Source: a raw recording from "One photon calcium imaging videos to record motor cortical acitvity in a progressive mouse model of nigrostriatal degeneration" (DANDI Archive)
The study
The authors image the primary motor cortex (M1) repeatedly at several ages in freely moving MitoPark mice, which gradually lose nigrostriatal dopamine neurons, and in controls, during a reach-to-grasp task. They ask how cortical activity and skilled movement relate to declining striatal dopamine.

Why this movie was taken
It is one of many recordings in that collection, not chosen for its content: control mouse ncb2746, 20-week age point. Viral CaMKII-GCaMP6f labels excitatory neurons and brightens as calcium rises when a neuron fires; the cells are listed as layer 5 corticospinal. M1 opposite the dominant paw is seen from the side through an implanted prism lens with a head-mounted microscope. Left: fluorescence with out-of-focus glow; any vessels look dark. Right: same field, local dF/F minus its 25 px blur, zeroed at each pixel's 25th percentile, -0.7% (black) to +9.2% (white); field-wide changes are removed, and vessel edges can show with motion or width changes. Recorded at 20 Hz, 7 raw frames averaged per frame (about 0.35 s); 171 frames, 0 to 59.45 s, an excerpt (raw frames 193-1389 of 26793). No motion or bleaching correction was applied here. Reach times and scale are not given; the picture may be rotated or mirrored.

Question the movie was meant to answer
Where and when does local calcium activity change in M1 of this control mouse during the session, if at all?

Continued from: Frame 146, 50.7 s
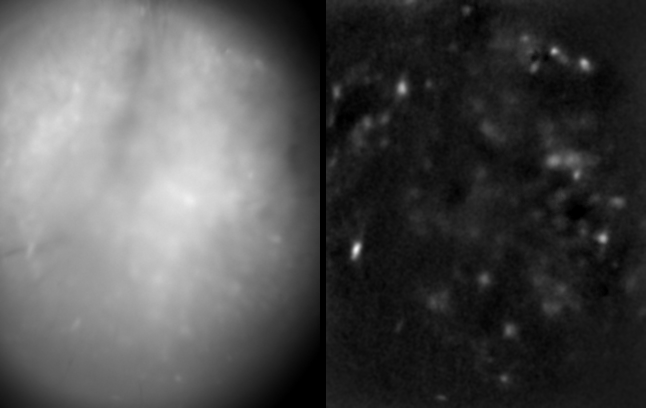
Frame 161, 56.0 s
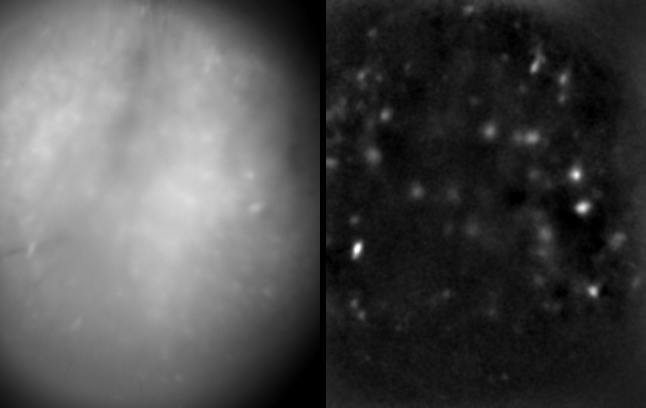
Firing spreads broadly across both sides of the vessel, then narrows to a few strong neurons. Between 51.8 and 53.2 s many somata join from the upper edge to the outer margin, consistent with widespread shared input. Most weaken by 54.2 s. The tissue hardly shifts and stays sharp over this time, so the narrowing is real.

An outer-margin cluster flares by 52.5 s and is largely spent by 55.3 s, while a neuron nearer the upper edge strengthens from about 52 s to 55.3 s, then begins to fall. Its neighbour ignites after 54.2 s and is strong by 56.0 s. Both stand out in raw fluorescence, so this handover is probably successive spike trains. The first sits within the touching pair that led near 11.5 s and the second where a neuron ignited at 5 s, so known members of the ensemble are being reused.

At the upper edge, scattered points give way by 55.3 s to one elongated source with a thin process, probably a dendrite, which soon dims. Far across the vessel, the elongated neuron crests near 54.2 s and has lost almost a third of its raw contrast by 56.0 s. It rises and falls smoothly through the population's brief surge, so it follows a slower drive of its own.

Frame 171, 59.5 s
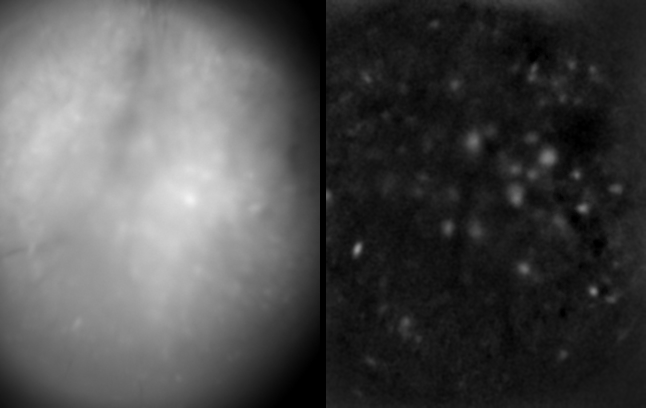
Firing moves from the outer margin back into the ensemble's interior as the last strong cells wind down. Of the two margin neurons that had handed over, one dims by 57.7 s, while its neighbour shows a small second rise near 57.4 s before fading. The elongated neuron across the vessel continues the slow decline that began before either of them peaked, reaching about a third of its crest by 59.5 s. These slow falls fit tapering spike trains.

At the upper edge, fine processes rise together at 57.0 s, peak near 57.7 s and fade within about a second, consistent with brief shared dendritic input.

Inside the ensemble, a diffuse patch appears faintly at 57.0 s and resolves by 58.4 s into several round somata. The tissue stays equally sharp, so neuropil or out-of-focus cells probably became active first, followed by somata in the focal plane. Two somata then strengthen, one also brightening in raw fluorescence, and another ignites nearer the vessel by 59.5 s. Local activity thus keeps turning over to the excerpt's end; its relation to reaching remains unknown.

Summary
In this control mouse, M1 excitatory neurons, listed as corticospinal, fire in small, changing sets. Spikes admit calcium and GCaMP6f reports it. Typical rises take about a second to fall by half, several times longer than GCaMP6f after a five-spike burst in slice dendrites (roughly 0.3 s; PMC5138832), suggesting continued or tapering firing. From 0 to 3.8 s, activity passes from one compact group to scattered neurons. It then concentrates again, with dominance moving among neighbours through 13.3 s. Upper-edge processes flare near 14 s and again at 16.4-17.8 s. Broad recruitment around 15-17 s ebbs to a lull, and a new set of somata ignites at 21.3-22.0 s, leaving two strong foci at 24.8 s. Individual neurons then relay activity (28-31 s), the ensemble's outer margin leads at 33.2 and 43.0 s, and cells on both sides of the vessel join at 38-39 s and again at 51.8-53.2 s. By 59.5 s, firing has returned to the ensemble's interior. Across the minute activity also thins: about 28 sources are active at once in the first 20 s but about 13 in the last 20 s, with most of the loss in the ensemble. Leaders recur: the places that lead at 5, 11.5, 13.3 and 33.9 s lead again at 56, 55, 29 and 43 s. Onsets cluster in time more than in time-shuffled data, as shared input would produce, but the circuit source is unseen.

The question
Partly answered. Local calcium activity changes throughout the minute, most often in the ensemble on one side of the vessel, also among upper-edge processes, and more sporadically across the vessel. Frames at 0.0, 13.3, 24.8, 33.2 and 59.5 s show different leading sources; 13.3 s shows the upper-edge event and 24.8 s the two foci. Tissue shifts stay within about 0.6 of a pixel and its sharpness shows no abrupt change, so strong rises are not motion or refocusing; a shift of that size can mimic changes of about 2%, mainly at vessel edges. The raw panel is the source of the dF/F, so agreement rules out subtraction artefacts but is not independent proof. Signals above the display range hide peak times, and background subtraction can darken tissue beside bright cells. The thinning may be partly bleaching, since raw fluorescence falls about 11%. Another control also thins, whereas this mouse two weeks earlier does not, so it may reflect behaviour or arousal. Without reach times this excerpt cannot link activity to movement or dopamine.

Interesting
1. An elongated neuron lying across a fine vessel rises for about six seconds and falls for about as long, cresting near 10.8 and 54.2 s at the same place, and is quiet for some thirty seconds between. A similar slow event occurs there in the same mouse at 18 weeks. It may be one cell with slow ramping firing, perhaps tied to posture or behavioural state; slow calcium in a labelled cell near the vessel is less likely. Confidence is high that it recurs, moderate on cause. Traces aligned to video, or juxtacellular recording, would test it.

2. Upper-edge sources flare repeatedly (13-14, 16.4-17.8 and near 57.7 s), but different points take part each time and their courses are almost uncorrelated overall. Branches of one layer 5 tuft in visual cortex are tightly correlated (r about 0.92; PMC6974354), so these are probably dendrites or small somata of many cells. Confidence is moderate. Sparse labelling with two-photon imaging would distinguish them.

3. Leadership passes between neighbouring cells over one to two seconds. Competition through local inhibition would make neighbours oppose each other, yet sources one to two soma widths apart are weakly positively correlated and less often opposed than distant pairs. Staggered recruitment fits better, though shared scattered light also raises that correlation. Confidence is high for turnover, low for mechanism. Source extraction with neuropil modelling, tests for repeated order against shuffled data, and interneuron silencing would help.

